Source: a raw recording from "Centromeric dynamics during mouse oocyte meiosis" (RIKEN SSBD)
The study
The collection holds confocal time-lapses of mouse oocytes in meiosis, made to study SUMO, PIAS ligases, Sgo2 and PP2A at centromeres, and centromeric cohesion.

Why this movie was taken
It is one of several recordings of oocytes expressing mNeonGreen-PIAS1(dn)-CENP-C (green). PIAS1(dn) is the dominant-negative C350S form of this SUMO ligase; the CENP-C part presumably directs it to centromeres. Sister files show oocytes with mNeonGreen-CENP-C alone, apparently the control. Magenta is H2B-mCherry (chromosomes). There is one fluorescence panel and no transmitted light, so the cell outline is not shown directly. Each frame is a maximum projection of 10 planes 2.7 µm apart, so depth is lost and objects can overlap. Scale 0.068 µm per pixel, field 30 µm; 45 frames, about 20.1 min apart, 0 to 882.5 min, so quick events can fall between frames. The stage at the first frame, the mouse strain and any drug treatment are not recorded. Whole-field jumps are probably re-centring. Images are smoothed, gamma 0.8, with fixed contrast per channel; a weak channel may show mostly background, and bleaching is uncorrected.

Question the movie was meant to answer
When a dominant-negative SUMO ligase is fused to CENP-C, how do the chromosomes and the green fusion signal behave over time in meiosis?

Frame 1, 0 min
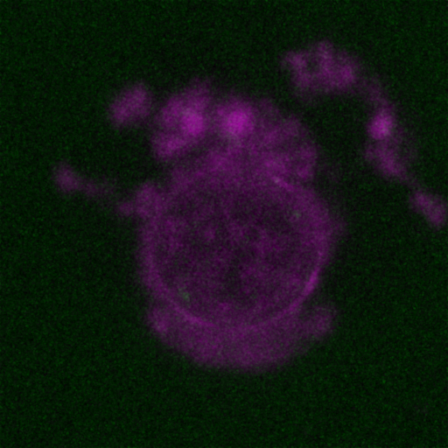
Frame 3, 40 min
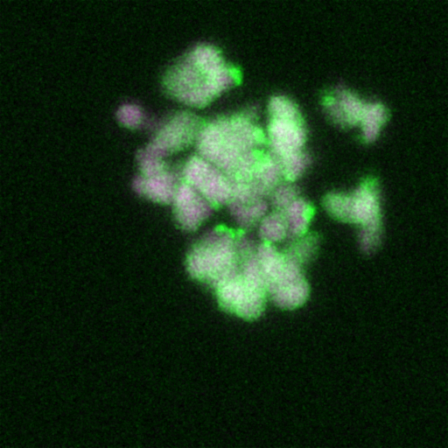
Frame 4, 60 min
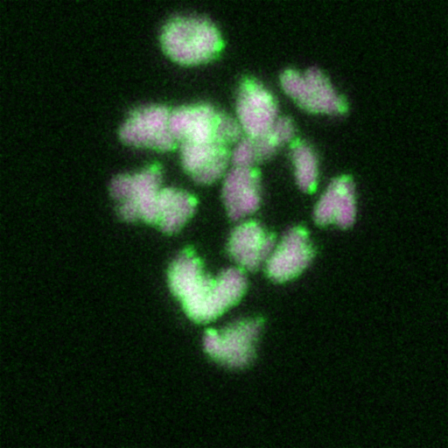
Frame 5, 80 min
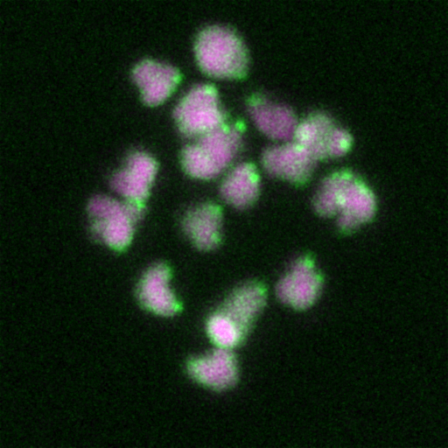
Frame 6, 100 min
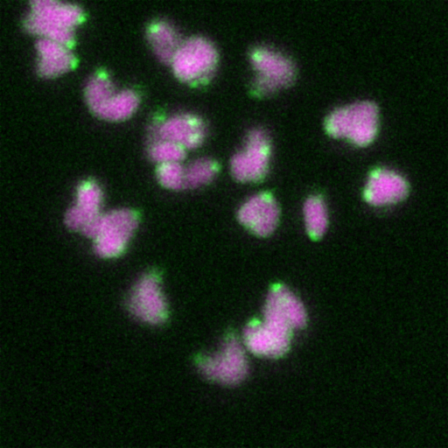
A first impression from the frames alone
Ligase-dead PIAS1 fused to CENP-C is nearly absent from prophase centromeres and loads only as meiosis resumes. Seen: at 0 min the fusion gives only a few barely visible foci on clear H2B-mCherry chromatin. At 20 min it forms about half a dozen discrete clusters, and by 40 min it is bright at chromosome edges and over arms. My notes record bright 0 min foci in oocytes expressing CENP-C alone. Inference: PIAS1(dn) overrides the prophase centromere targeting of CENP-C, by cytoplasmic retention, by sequestration, or because loading itself needs local SUMO ligase activity. The consequence matters for design: the fusion would be a centromeric SUMO inhibitor only after envelope breakdown, leaving prophase centromeres largely untouched. Low expression at the start is an alternative.

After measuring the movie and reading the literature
Centromere-targeted SUMO blocker stays outside the prophase nucleus
In four of four mouse egg cells, a centromere-targeted inactive SUMO enzyme was dimmer over the nucleus than in the cytoplasm before division resumed and reached the chromosomes only around nuclear envelope breakdown, whereas the control centromere protein already marked prophase centromeres in two of two cells; why it is kept out was not tested.

What could not be tested comes first. No ligase-active or size-matched fusion is listed, the source paper could not be read, and contrast is set separately for every movie. The cause of the behaviour below is therefore open.

The first reader's observation holds. In 4 of 4 oocytes expressing ligase-dead PIAS1 fused to CENP-C, chromatin at 0 min is darker in green than the cytoplasm (0.67-0.84), and it is bright by 30-40 min. In 2 of 2 oocytes expressing CENP-C alone, centromere foci are already strong at 0 min, 180-196 times noise, and near their later maximum. Two fusion oocytes, L16 and L13, do have a few weak genuine foci at 0 min, so 'nearly absent' is right and 'absent' would be wrong.

The useful addition is where the protein is. All four fusion oocytes have a dark green hole over the germinal vesicle (0.61-0.81 of distant cytoplasm), while both controls have a nuclear excess. By the next frame the hole has filled in the 3 of 3 oocytes where that frame exists (0.92-1.19), and in both controls the nuclear excess drops at the same step. One L26 interval shows the nucleus disappearing in transmitted light as this happens. The simplest reading is that the fusion waits in the cytoplasm and gains access when the envelope opens.

One oocyte limits this. L14 at 20 min has an almost filled hole but chromatin is still unloaded. Entry may precede loading by some minutes, or loading may need a further M-phase change.

Could the imaging have produced it? A maximum projection includes cytoplasm above and below the nucleus, so it weakens a true hole and cannot create one. Missing autofluorescent organelles could create one, and chromosome glare could help fill it; L14 filled without bright chromatin, and L26 remains about 95% filled after a rough glare correction. Smoothing could hide very faint foci, and clipping affects only the peak frames. Low expression is unlikely because cytoplasmic signal is highest at 0 min, but my pool estimate rests on assumed sizes and an unknown black level, and cytoplasm also fades in controls.

Loading after breakdown does not need the fusion's own ligase activity, because the dead form loads in 4 of 4. Ligase-dead PIAS1 is nuclear in fibroblasts (PMC4907222), which argues against the point mutation itself as the cause. Size, masked import or cytoplasmic binding remain.

For users, in these four oocytes the tool is mainly a post-breakdown reagent. Whether the few prophase molecules matter is unknown. Envelope gating of a large fusion is ordinary, here in a new case.

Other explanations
1. Low or still-rising total expression at 0 min: 0.1. Against: cytoplasmic green is highest at 0 min and falls (L16 55 to 38, L14 57 to 35 by 80 min). A rough budget (assumed 80 µm oocyte, 3-6 µm chromosome depth) gives a cytoplasmic excess 8-30x the peak chromosomal signal. The budget was not validated: the cytoplasmic fall is far larger than the chromosomal gain, so bleaching, degradation or autofluorescence loss also contribute, and cytoplasm falls in controls too (L15 9.1 to 4.6; L7 16.4 to 11.3).

2. Hole is only missing organelle autofluorescence: 0.1. Against: it fills within one frame in 3/3. In L26 the transmitted-smooth zone goes from 27.0 (granular 35.6) to 32.6 (31.7). Out-of-focus chromosome glare accounts for part: scaling frame 4 glare to frame 2 leaves about 0.95-0.97 of far cytoplasm against 0.79-0.91 at 0 min (hand calculation). For this rival: organelles could mix in, and L7 after envelope opening has a slight hole (11.4/12.7).

3. Loading needs SUMO ligase activity: 0.05 after NEBD, where the dead fusion loads in 4/4; a prophase-only requirement is not excluded. Dead PIAS1 C351A still reaches nuclear sites in fibroblasts (PMC4907222).

4. Sequestration inside the GV: 0.05; no nuclear pool seen in 4/4.

5. Loading needs an M-phase change beyond access: 0.4 as an added factor, supported by L14 at 20 min.

6. Stage mismatch: rejected; GV intact in L26 and L15, decondensed perinucleolar chromatin in 6/6 at 0 min.

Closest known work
Nearest opened: PMC4907222 (passages). Same: fluorescent ligase-dead PIAS1 (C351A) localised. Differs: human fibroblasts, no CENP-C, and it is nuclear. Left as new: PIAS1(dn)-CENP-C being kept out of the mouse GV until NEBD.

PMC10721191 (passages): Drosophila oocyte CENP-C loads and exchanges in prophase; agrees with the control, no PIAS fusion.

PMC9194678 (passages): SUMO is present in nucleoplasm and pericentromeric heterochromatin of mouse prophase oocytes; no PIAS fusion.

PMC12436617 (passages): cites Ding et al 2018 for SUMO/PIAS in cohesion after anaphase I; nothing on localisation.

PMC3334497 (passages): PIAS1 and GATA4, not informative here.

PMC9747930 (abstract only): DRP1 reaches kinetochores after NEBD in mouse oocytes; similar timing, unrelated protein.

Ding et al 2018: not opened.

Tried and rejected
Repeated frames and bleed-through, stage mismatch, low expression (unlikely rather than excluded), organelle hole and glare. Withdrawn: my earlier claim that whole-chromosome coating is at least twofold stronger relative to centromeres in fusion oocytes. With the top 10 foci, fusion is 1.5-2.5 in frames 3-4 against 4.4-5.7 in controls, but fusion frames clip; with the top 40 foci, fusion is 1.4-2.0 against 2.4-4.0 in control L15 over frames 3-4 and 1.9 at its frame 2 (L7 output was cut off). Control chromosomes also brighten briefly (green/red 0.20 to 0.58; 0.23 to 0.48). Ten literature searches found no report of this fusion's prophase localisation in oocytes.

